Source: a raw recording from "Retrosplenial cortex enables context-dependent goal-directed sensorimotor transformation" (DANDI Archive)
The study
Thirsty head-fixed mice learn to lick for water within 1 s of a 3 ms deflection of one whisker, rewarded only while one of two background noises plays (alternating every 20 trials); licking after a 10 ms tone is always rewarded. The authors image left dorsal cortex to ask how context changes the flow of activity from sensation to movement.

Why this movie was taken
It is one of many task recordings, not chosen for its content. Awake mouse PB189 (female, P69) carries jRGECO1a (line inferred); brighter means more population calcium, though blood volume also alters brightness. Single-panel widefield dF/F through the skull; no single cells. Anterior right, lateral up, midline along the bottom; top right is outside the brain and can flicker. 200 frames, 0-29.85 s, 0.15 s apart (15 raw frames averaged); pixels 27.8 µm. Each pixel's 25th percentile is subtracted; black -2.5%, white +12.5%; no haemodynamic or motion correction here. Events: 2.9 s whisker deflection, no lick; 12.5 s tone, first lick ~12.8 s; 20.2 and 29.5 s no-stimulus trials, no lick. Other movements are unlisted; the background noise is not given. Approximate positions (x, y %): whisker S1 (36,42), whisker S2 (34,26), auditory (26,18), tongue/jaw S1 (61,41), tongue/jaw M1 (74,52), anterolateral motor (80,66), whisker M1/M2 (70,81), retrosplenial (43,90).

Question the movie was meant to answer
Does cortical calcium change around the whisker, tone, no-stimulus and licking events, and if so where and when?

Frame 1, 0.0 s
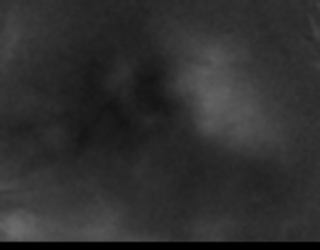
The left dorsal cortex of an awake, thirsty mouse is idling between events, with modest, uneven activity before any listed stimulus. jRGECO1a, probably in excitatory neurons, reports calcium entering as they fire; each pixel pools many cell bodies and much neuropil, so this is a population signal that outlasts the spikes and carries some blood-volume change.

In mice generally, a whisker deflection travels via brainstem and thalamus to whisker S1 and S2, then on to whisker motor cortex. Tones reach auditory cortex, and licking engages tongue/jaw sensory and motor areas along with anterolateral motor cortex. The experiment asks whether context gates the step from sensation to licking, since the same deflection is worth acting on only under one background noise.

At this moment tongue/jaw S1 and the adjoining tongue/jaw M1 sit about 1.5-3% above their own low baseline, while whisker S1 and S2 are about 1% below theirs. Retrosplenial cortex and the posterior midline are also mildly raised. The orofacial patch could reflect spontaneous jaw or tongue movement, decay after an earlier lick, or ongoing internal fluctuation; one frame cannot separate these, nor show what state whisker cortex will be in when the deflection comes.

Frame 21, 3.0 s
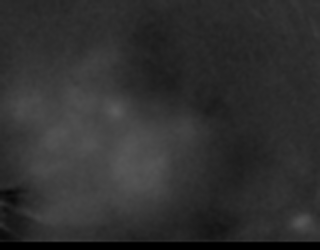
Whisker S1 now shows a small, focal calcium rise of about 2.5%, some 0.1 s after the deflection. Whisker S1 had already drifted up to about 1% over the preceding half second, but without a focal spot; the spot is new and sits at the expected whisker site, so it is probably thalamic input driving the deflected whisker's barrel column and its near neighbours. S2 is at most faintly raised and whisker motor cortex stays low, so no clear spread along the sensorimotor route is visible yet.

A broader, weaker rise covers cortex medial and posterior to whisker S1. Vessel streaks at the posterior midline change abruptly in this same frame and a small bright spot appears at the frontal midline; together these mark a brain shift, so the mouse probably twitched just after the deflection. The frontal spot is therefore more likely motion than firing, and whisking or body feedback may add to the S1 response.

Before the stimulus, tongue/jaw cortex switched on and off repeatedly: up at 0.4 s, down at 1.1 s, up at 1.5 s, down to about -2% at 2.5 s, and back to about 1-2% by 2.9 s. It has just dropped below baseline again, consistent with no lick so far. Such reversals within 0.2-0.4 s argue against simple decay after an earlier lick and suggest spontaneous orofacial movement or internal fluctuation.

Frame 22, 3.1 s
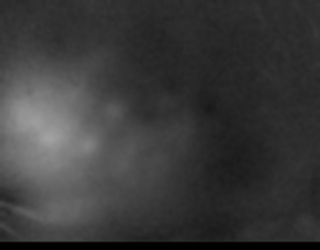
Posterior cortex, mostly the visual areas behind whisker S1, has switched on abruptly, rising from about 2% to nearly 7% within 0.15 s. The strongest patches, including a small one at the anteromedial edge that may be a higher visual or parietal area, grow where faint elevations already lay at 3.0 s. The activity thus strengthens in place rather than visibly travelling from S1. Such a fast, smooth rise suggests synchronous population firing more than slower blood-volume change.

Whisker S1's focal response persists but stands out slightly less, while S2 and whisker motor cortex show no clear recruitment, so the deflection's usual sensorimotor route does not explain the posterior event. It follows the brain shift at 3.0 s by one frame, which makes a brief body or eye movement, or the arousal that goes with it, the likeliest driver. The deflection may have startled the mouse into that movement, but one trial cannot show it. Tongue/jaw and anterolateral motor cortex stay low, consistent with no lick. The frontal-midline spot has mostly faded, as a movement artefact would.

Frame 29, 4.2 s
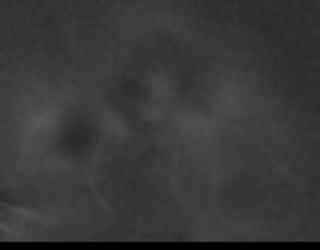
The posterior burst was brief, and activity then rose separately in lateral orofacial cortex. Visual areas hold near 7% through 3.3 s, then fall to about 3% by 3.8 s and 2-3% by 4.1 s, as expected if firing stopped and jRGECO1a released its calcium. As they decline, a band along the lateral and frontal edge rises, strongest between tongue/jaw S1 and M1 at roughly 3-4% around 3.5-3.9 s. At 3.8 s a second, compact peak near 4% appears between it and whisker S1, probably in the snout or lip part of S1, and is gone a frame later. The whole band has faded by 4.2 s. Whisker S1 stays at 1-2%, so no continuous wave crosses it.

The orofacial rise comes 0.4-1.0 s after the deflection, within the reward window, yet no lick is recorded. It may reflect jaw, snout or facial movement, unexecuted lick preparation, or a spontaneous fluctuation.

The anterior edge of posterior cortex, between the earlier visual peak and whisker S1, drops locally between 4.1 and 4.2 s, probably a local pause in firing, though vessel lines nearby make motion or blood-volume contributions possible.

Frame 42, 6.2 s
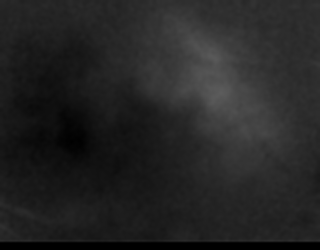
Cortex has returned to spontaneous activity: the reward window closed at 3.9 s and no listed event falls in this interval, yet orofacial areas swing between bursts and pauses within one or two frames. Lateral tongue/jaw cortex is below baseline at 4.5 s, then at 4.7 s a burst near 5% lights snout S1 and spreads through tongue/jaw and anterolateral motor cortex. By 4.8 s only the snout patch, between tongue/jaw cortex and whisker S1, remains. It shrinks at 5.0 s, standing against tongue/jaw cortex that has sunk to about -2%, and is itself below baseline at 5.1 s. Tongue/jaw S1 and M1 rise again to 2-3% at 5.3-5.4 s, weaken by 5.8-6.0 s while activity persists more medially, and strengthen to about 2-3% by 6.2 s. Different patches peaking in turn fit small unscored jaw, snout or facial movements, or internal fluctuation, better than a slow after-effect of the whisker deflection. Reversals this fast also fit changes in firing better than blood volume.

Visual cortex still sat near 3% at 4.5 s, then sank to about -2% by 6.2 s, probably reduced firing, possibly with delayed blood-volume change. The local dip seen there at 4.2 s had refilled by 4.5 s, so it was brief, but the same site is now lowest.

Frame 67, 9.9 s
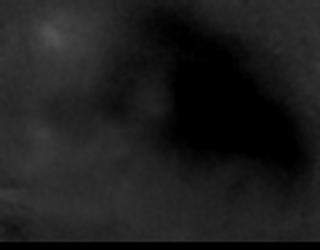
Tongue/jaw cortex has swung from spontaneous bursts into a string of deep, brief pauses, with no listed event to trigger either. The orofacial band climbs to about 4-5% at 6.8 s, dips below baseline at 7.4 s and bursts again to 4-5% at 7.7-8.0 s. Visual cortex meanwhile falls below the display floor (-2.5%), first at 6.3 s and then from 7.4 to about 8.1 s. By 8.1 s a likely snout patch of S1 and anterolateral motor cortex rise together, and by 8.7 s all are back near baseline.

Tongue/jaw S1 and M1 then drop to about -2% or below at 8.9 s together with snout and anterolateral cortex, partly recover at 9.0 s, reach the floor at 9.2-9.3 s, and ease again by 9.8 s as snout S1 flashes to about 4%. At 9.9 s they are back at the floor, with the low zone widened toward whisker S1 and medially. The pauses last roughly 0.15-0.5 s each, with a sharp posterior border; that speed suggests local loss of firing, although blood-volume change may deepen it. In a delayed-lick task, tongue/jaw cortex is briefly suppressed after the whisker cue in trials where trained mice go on to lick (PMC8285666); no cue precedes these pauses, so a still jaw or a spontaneous down-state is the likelier guess. The weak patch posterior to auditory cortex at 9.9 s precedes the tone by 2.6 s, so the tone cannot explain it.

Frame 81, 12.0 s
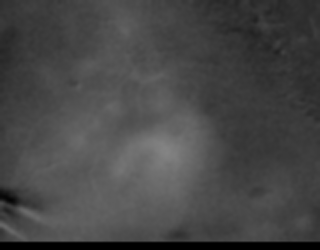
A probable body movement has now engaged medial somatosensory cortex, half a second before the tone. First, the tongue/jaw pause ends in a burst: within one frame, by 10.1 s, snout S1 and tongue/jaw S1 jump from below baseline to about 4-5%, with a smaller patch near anterolateral motor cortex. Snout S1 fires again at about 3% at 10.4 s, after which the region dims. So fast a reversal suggests resumed firing more than blood-volume change.

By 10.9 s, cortex medial and anterior to whisker S1, probably limb and trunk S1, switches on in an arc while lateral and posterior areas fall. It strengthens at 11.3 s, alongside a patch near parietal or visual cortex, weakens at 11.7 s as a spot appears anterior to whisker S1, then returns at about 5% by 12.0 s. Shifting limb or trunk feedback would explain this better than whisker input.

Streaks at the posterior midline, a bright spot at the frontal midline and new texture outside the brain support movement, but mean that some of the widespread darkening at 10.9 s and brightening by 12.0 s could be motion; arousal may also contribute. The tone will therefore arrive in an already active cortex.

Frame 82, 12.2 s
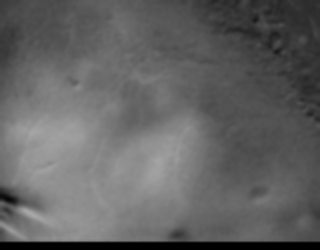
Posterior cortex, mainly the visual areas, has joined the limb/trunk activity in a second abrupt burst, about 0.3 s before the tone. Visual cortex climbs from roughly 2-3% to 6% within one frame, rising across its whole extent rather than as a front spreading from limb/trunk S1. Its speed and size resemble the burst at 3.1 s, but no whisker deflection precedes it. This weakens the case that the whisker triggered that earlier event and favours a recurring spontaneous, arousal- or movement-linked state.

Limb/trunk S1 also strengthens to about 6%, its peak moving medially as the arc fills in, perhaps because a different body part is now engaged. Whisker S1 and tongue/jaw cortex rise less and stay comparatively low, so whisker input or licking is unlikely to drive this.

Vessel edges and texture outside the brain have sharpened, supporting continued movement; part of the general brightening may be motion, but the regional pattern suggests real firing.

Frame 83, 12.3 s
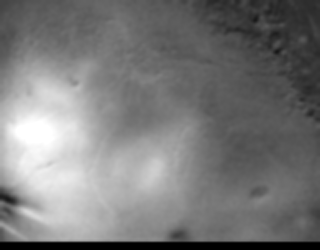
Visual cortex has escalated from a broad rise to an intense burst, still about 0.2 s before the tone. Within one frame it jumps from roughly 6-7% to 10-11%, and a core, probably in primary visual cortex, exceeds the display ceiling (12.5%), well above the 3.1 s event. The focal core and steep anterior edge suggest dense synchronous firing there; blood volume changes more slowly, and the nearby vessel edges barely shift, so motion cannot explain most of it.

Limb/trunk S1 sharpens in parallel to a small medial focus near 9%, while the arc's anterior limb does not grow, perhaps because feedback now comes mainly from one body part. The two peaks stay separated by less active cortex, arguing against one spreading wave. Whisker S1, auditory and tongue/jaw cortex gain only about 1% or less. In other mice, running, arousal, blinks and eye movements can drive visual cortex; any of these could coincide with a body movement here.

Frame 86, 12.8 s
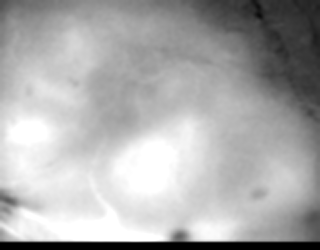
Auditory cortex has probably answered the tone, within a cortex already driven hard by movement or arousal. In the frame that spans tone onset, visual activity widens and limb/trunk S1 reaches the display ceiling, continuing rises that began earlier. A distinct patch then appears at the auditory site by 12.6 s, about 0.1 s after tone onset, as expected for thalamic input: auditory cortex climbs from 6% to 10% in one frame. The patch is already less distinct by 12.8 s.

The saturated visual core contracts while limb/trunk S1 expands, then extends anterolaterally, weakening my single-body-part suggestion. In other mice, sounds evoke small body movements within about 50 ms, and these account for sound-driven activity in visual cortex (PMC9905016), so the tone itself may now add to the movement-linked activity. Tongue/jaw and frontal cortex brighten most between 12.6 and 12.8 s, tongue/jaw S1 reaching about 8%, with a stronger patch near anterolateral motor cortex. This coincides with the first lick and could combine motor command, orofacial feedback and arousal; 0.15 s sampling cannot order them. Whisker S1 rises too but stays among the least active areas.

Retrosplenial and medial frontal cortex also surge, but a vessel brightens there and texture outside the brain shifts. Calcium-insensitive tdTomato mice also show smaller midline and frontal signals (PMC8285666), so part of this surge is not calcium.

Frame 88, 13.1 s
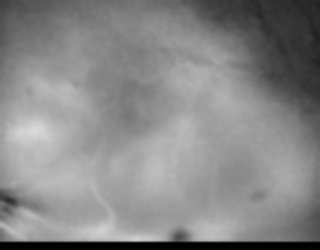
The movement- or arousal-linked burst is collapsing across most of the dorsal cortex, while tongue/jaw cortex is comparatively spared. Limb/trunk S1 falls from above the display ceiling to about 11% at 12.9 s and about 8% now, and retrosplenial cortex drops from 11% to 7%. Visual cortex declines more slowly and keeps a core near 10%. Firing has probably dropped abruptly as the indicator releases its calcium; blood volume rising about a second after the burst began could deepen the fall, and fading texture outside the brain suggests that movement is easing.

Tongue/jaw S1 holds near 8% through 12.9 s and is still about 7% now, so the lateral orofacial band stands out more from its neighbours. This selective persistence supports lick-related motor drive and feedback beyond global arousal, although no licks after the first are listed. Auditory cortex loses its distinct patch, consistent with a brief tone response. Whisker S1 remains among the least active areas.

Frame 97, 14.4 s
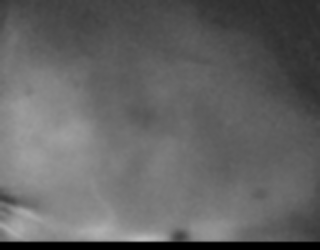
Tongue/jaw cortex has now lost its lick-associated activity, falling from about 7% to 3% by 13.8 s and staying low. The selective persistence I described was therefore brief. Any later licks are unlisted, so this could mean licking stopped, or that cortical drive fell while licking continued; delayed blood-volume change may also lower the signal.

Whisker S1 then produces a compact calcium spot at 14.0-14.1 s, with no listed deflection, and a weaker patch appears anterior to it. Such focal activity suggests input to a few barrel columns, probably from whisking, self-touch or contact with an object such as the spout. Both are gone by 14.4 s.

Visual cortex dims until 13.8 s, brightens again through 14.1 s, then fades to roughly 6%, now the broadest remaining activity. Texture outside the brain persists from 13.5 to 14.1 s and disappears by 14.4 s, so movement had not simply eased by 13.1 s. Renewed movement or arousal probably explains the visual rebound, with some motion contamination along the midline.

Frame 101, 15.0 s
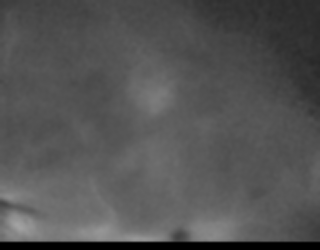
The movement- or arousal-linked visual activity is switching off while activity passes to body and face parts of somatosensory cortex. Visual cortex falls steadily from about 6% to 2%. Its centre dims first, briefly leaving an arc along the anterior edge, perhaps higher visual areas outlasting primary visual cortex. The fall fits a sharp drop in firing followed by calcium unbinding from jRGECO1a.

Limb/trunk S1 meanwhile climbs to about 6% by 14.7 s and fades to 3-4% by 15.0 s. The vessel streaks at the posterior midline reverse at 14.6-14.7 s and stay reversed, and faint texture appears outside the brain, so the mouse probably changed posture, which would feed limb and trunk cortex. A small, weak spot returns at the whisker S1 site at 14.6-14.7 s. A compact patch anterior to it, probably snout or anterior whisker cortex, is faint at 14.7 s and clear at 4-5% by 15.0 s, as its surroundings darken. With no listed stimulus, whisking, sniffing or facial contact could explain it. Tongue/jaw cortex stays low, so licking is a less likely cause.

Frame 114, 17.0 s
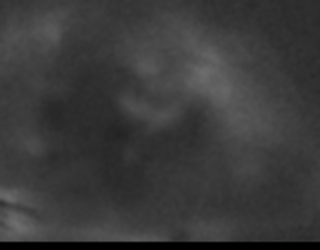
Cortex has dropped from the movement- or arousal-linked state into patchy spontaneous activity, with regions falling quiet and recovering in turn. Visual cortex goes first, from about 2-3% to below baseline by 15.3 s; the low zone shrinks and shifts medially and anteriorly by 15.6 s, then gives way to a rebound near 3% by 16.2-16.4 s. Its speed and compactness fit a brief local pause in firing, as population down-states do in quiet wakefulness, better than blood-volume change.

The 15.0 s snout patch fades by 15.3 s and weakly recurs at 15.6 s, before tongue/jaw and snout S1 sink toward or below baseline at 15.9 s, with a milder retrosplenial dip. Tongue/jaw M1 recovers to 2% at 16.2 s, sags again at 16.4-16.5 s and returns by 16.6 s, while snout S1 stays low; by 17.0 s a lateral band across tongue/jaw S1 and M1 reaches about 3%. A thin arc beside whisker S1, probably a few barrels or snout territory, joins it. With no listed stimulus, jaw, snout or whisker movement could explain this, as could internal fluctuation.

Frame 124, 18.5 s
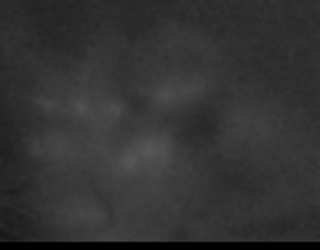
Orofacial cortex has swung from activity into a short pause and a brief burst, and limb/trunk S1 is now coming back on. The tongue/jaw band fades from 17.2 s as a low zone, first medial to it in probable forelimb S1, spreads laterally and takes tongue/jaw S1 and adjoining M1 to about -1.5% by 17.6 s. The snout patch collapses with them in that frame, then returns alone near 2% at 17.7 s, with a sharp border against the still silent zone. The low zone largely refills by 17.9 s. Such fast switching fits local pauses in firing better than blood-volume change, much as at 9.2-9.9 s but shorter.

After a nearly flat spell at 18.0-18.2 s, tongue/jaw and snout cortex flash together to about 3% at 18.3 s, again without a listed event, and fade one frame later. At 18.5 s medial limb/trunk S1 reaches about 2-3%, with a weaker snout patch and small spots from visual cortex to whisker S1. Posterior midline streaks invert between 18.3 and 18.5 s, showing that the brain shifted, so a posture change may drive this, though some fine structure could be motion.

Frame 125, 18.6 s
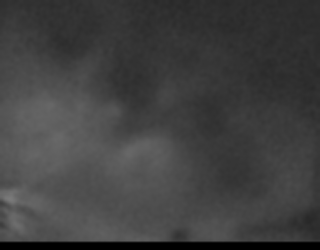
A third posterior switch-on has begun, again with no listed stimulus: the next event, a no-stimulus trial, is 1.6 s away. Visual cortex climbs from about 1% to 3-4% within one frame, and the small spots seen there at 18.5 s are absorbed into one broad rise. Limb/trunk S1 strengthens in the same frame, to about 3%, with a crisp lateral edge, and retrosplenial cortex brightens more mildly. This pairing resembles the start of the pre-tone burst at 12.0-12.2 s, though it is weaker, and supports a recurring movement- or arousal-linked state rather than a sensory response.

The snout patch weakens, whisker S1 holds near 2% and auditory and tongue/jaw cortex stay at 1% or less, so facial input or licking is an unlikely driver. The posterior midline streaks flip again and sharpen, which fits a body movement shifting the brain. Motion may therefore account for part of the medial brightening, but less easily for the broad visual rise.

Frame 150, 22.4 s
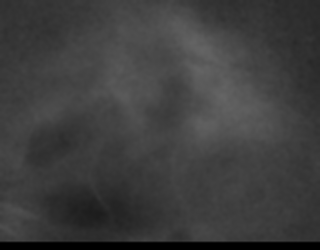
Tongue/jaw cortex has again flipped between pauses and bursts around the no-stimulus trial at 20.2 s. The visual and limb/trunk rise fades to about 2% by 19.2 s, so unlike the pre-tone event I compared it with, it never escalated. Tongue/jaw S1 dips slightly below baseline at 19.6-19.8 s, rebounds to about 3% at 19.9-20.0 s, and only then sinks again. The deepest pause, close to -2.3% in a band reaching M1 and anterolateral cortex, comes at 20.4 s, about 0.2 s into the trial, and has lifted one frame later except in a lateral remnant. Nothing was presented, so spontaneous cycling or a still jaw explains it better than a response.

A patch spanning whisker S1 and snout S1 stands at 2-3% at 20.4 s. It is broader than the 3.0 s response and centred anterior to it, and it contracts into a strong burst of snout S1, about 6%, at 20.7 s that vanishes by 20.9 s. Sniffing or a snout twitch is a likely cause.

Visual cortex, near 5%, and limb/trunk S1, near 4%, are active again at 21.0 s just as the brain shifts, so movement is probable. Tongue/jaw cortex returns at 21.4-21.6 s, snout and limb/trunk S1 follow at 21.8-21.9 s during another shift, and tongue/jaw cortex rises again to about 3% by 22.4 s as visual and retrosplenial cortex quieten, consistent with renewed orofacial movement.

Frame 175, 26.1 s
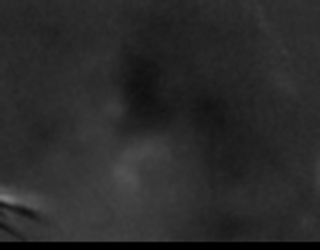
Cortex keeps cycling through local bursts and pauses, with no listed event in this interval. Snout S1 bursts to nearly 6% at 22.8 s while visual cortex, quiet at 22.4 s, rebounds to about 5%. Snout S1 and its whisker S1 border then fall into a compact low zone at 23.1-23.6 s, lowest near -2%, and activity is weak almost everywhere by 23.9-24.3 s, just after another brain shift.

Tongue/jaw cortex peaks at about 3.5% at 24.6 s. A clear patch near 3% then appears at the auditory site at 24.9-25.1 s although no tone played. Background noise, self-made sound or spontaneous firing could drive it, so the site is not silent without tones; still, the 12.6 s patch stood out from its surroundings more sharply.

Tongue/jaw cortex bursts to about 4% at 25.4 s, drops below baseline through anterolateral motor cortex at 25.5 s beside a small active snout or forelimb spot, and is back near 2-3% at 25.7 s. A pause this short, between two bursts and outside any trial, favours spontaneous cycling over stimulus-specific withholding.

At 25.9-26.0 s a focal spot lights the site of the 3.0 s whisker response. By 26.1 s it is fading, probable snout S1 is low and limb/trunk S1 forms a weak arc near 2%. The posterior midline streaks change strongly as the spot appears, so a body twitch with whisking could explain it; in other mice the two occur together (PMC13326863).

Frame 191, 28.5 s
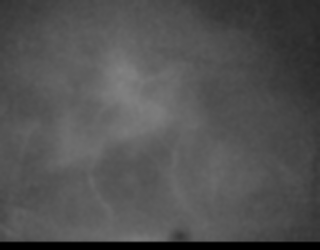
Orofacial cortex has come out of its pause in two bouts, with no listed stimulus. Snout S1, the silent zone at 26.1 s, and tongue/jaw S1 rise together to about 3% by 26.6 s; the sharpest peak lies at tongue/jaw S1 at 26.9 s, but both areas stay active until 27.0 s. At 27.2-27.3 s the brain shifts abruptly, tongue/jaw cortex switches off, a focal spot appears at the whisker S1 site, and limb/trunk S1 climbs to about 4% by 27.5 s, as a body twitch with whisking would produce. Snout and tongue/jaw S1 then return more strongly and together, near 5-6% and 4-5% at 27.8-28.1 s, centred on their shared border. Simultaneous rises suggest sniffing or grooming-like movements of the whole snout and jaw, or one spontaneous event covering the face map.

At 28.2 s a patch near 5% appears at the auditory site with no tone. By 28.5 s tongue/jaw cortex has dimmed and activity has shifted posteriorly into whisker S1, the S2 border and anterior visual cortex, perhaps with whisking.

Almost all cortex now sits 2-4% above its baseline, consistent with arousal, but vessels stand out brighter than tissue, so blood-volume change or brain shift probably contributes. The no-stimulus trial at 29.5 s will therefore begin from an unsettled state.

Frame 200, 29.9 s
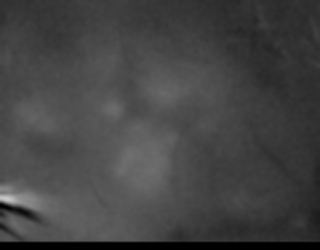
The cortex ends the movie still cycling by itself, with activity now reaching whisker motor cortex. Whisker M1/M2 climbs to about 4-5% by 28.9 s within a broader medial rise, as a compact low zone opens in visual cortex. At 29.1 s a small spot near 5% appears at the whisker S1 site, limb/trunk S1 reaches a similar level, and by 29.3 s visual cortex has swung from about 1% to 5%. The posterior midline streaks strengthen through these frames, so the brain shifted and part of the medial signal may be motion. A body twitch with whisking would engage all these areas. Motor cortex peaks one frame before S1, which would fit a whisk followed by whisker feedback, but the broad medial rise makes that order weak evidence and whisker videos would be needed.

By 29.4 s whisker M1/M2 has gone quiet and tongue/jaw cortex is already rising, before the no-stimulus trial at 29.5 s. It reaches about 3% at 29.6-29.7 s without a recorded lick, so orofacial activity here does not predict licking. By 29.9 s it fades, limb/trunk S1 switches on near 3-4%, and the whisker S1 spot recurs. Such unprompted focal spots resemble the 3.0 s response, so isolating stimulus or context effects requires averaging many trials.

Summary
Population calcium in this awake mouse's left dorsal cortex is dominated by ongoing activity, with regions switching on and off within one or two 0.15 s frames. After the whisker deflection at 2.9 s, whisker S1 rises weakly and focally at 3.0 s as the brain shifts slightly, then visual cortex bursts at 3.1-3.3 s. Lateral orofacial cortex rises at 3.5-3.9 s without a lick. Tongue/jaw and snout cortex then alternate bursts (4.7, 6.8, 7.7-8.0 s) with brief pauses, deepest between 8.9 and 9.9 s, ending in a burst at 10.1 s.

The largest event precedes the tone: limb/trunk S1 activates from 10.9 s and visual cortex surges at 12.2-12.4 s, probably with movement or arousal. A patch at the auditory site follows at 12.6 s, and tongue/jaw cortex brightens by 12.8 s, when the first lick occurs. It stays near 7% at 13.1 s while limb/trunk S1 collapses, then fades by 13.8 s. Afterwards, visual, limb/trunk, snout, whisker and tongue/jaw regions keep alternating without listed stimuli. Fast areal changes favour firing: tongue/jaw S1 can lose nearly 4% in one frame here, against about 1% in a calcium-insensitive tdTomato mouse. Midline and vessel brightening also occurs in that mouse, so blood volume and motion contribute there.

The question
The movie answers this partly. Calcium changes around each event, but apart from the burst around the tone it changes as much between events. Whisker S1 rises focally at 3.0 s, without clear spread to S2 or whisker motor cortex. The auditory patch at 12.6 s fits a tone response and is the sharpest at that site, though weaker patches appear at 24.9 and 28.2 s without a tone. Tongue/jaw activity at 12.8-13.1 s fits licking, although it overlaps a burst begun before the tone. The no-stimulus trials meet ongoing tongue/jaw cycling: up just before 20.2 s and lowest at 20.4 s, and already rising at 29.4-29.7 s. One trial of each stimulus, with the background noise unknown, cannot show a context effect.

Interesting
1. Tongue/jaw cortex falls silent with sharp borders at 8.9-9.9, 17.6-17.7, 20.4 and 25.5 s, each pause lasting about 0.15-0.5 s, with bursts close by. In a delayed-lick task such suppression follows the whisker cue in hit trials (PMC8285666); none of these follows a cue. Local down-states or a still jaw are likelier. I am confident of the drops, not their cause. Haemodynamic correction, jaw video and electrophysiology would separate these.

2. Visual cortex and limb/trunk S1 often activate together (12.2, 18.6, 21.0, 29.1 s), escalating strongly only around the tone. Their fastest rises cluster at moments when vessel patterns show the brain shifting, whereas tongue/jaw bursts do not, so a movement or arousal state is probable. The 3.1 s visual burst also follows a shift, so the deflection may have acted by startling the mouse. Pupil, face and body tracking could test it, as could comparing lick responses by pre-stimulus state.

3. The exact whisker S1 site of the 3.0 s response lights up without listed deflection (14.0, 26.0, 27.3, 29.1, 29.9 s), mostly as the brain shifts. Whisking during small body twitches (known in other mice, PMC13326863) could recruit a few barrel columns, or motion could sharpen the spot. The site matches the deflection-evoked spot in another recording of this mouse, so I am fairly sure it is the stimulated whisker's territory. Whisker video and whisker trimming could test the cause.

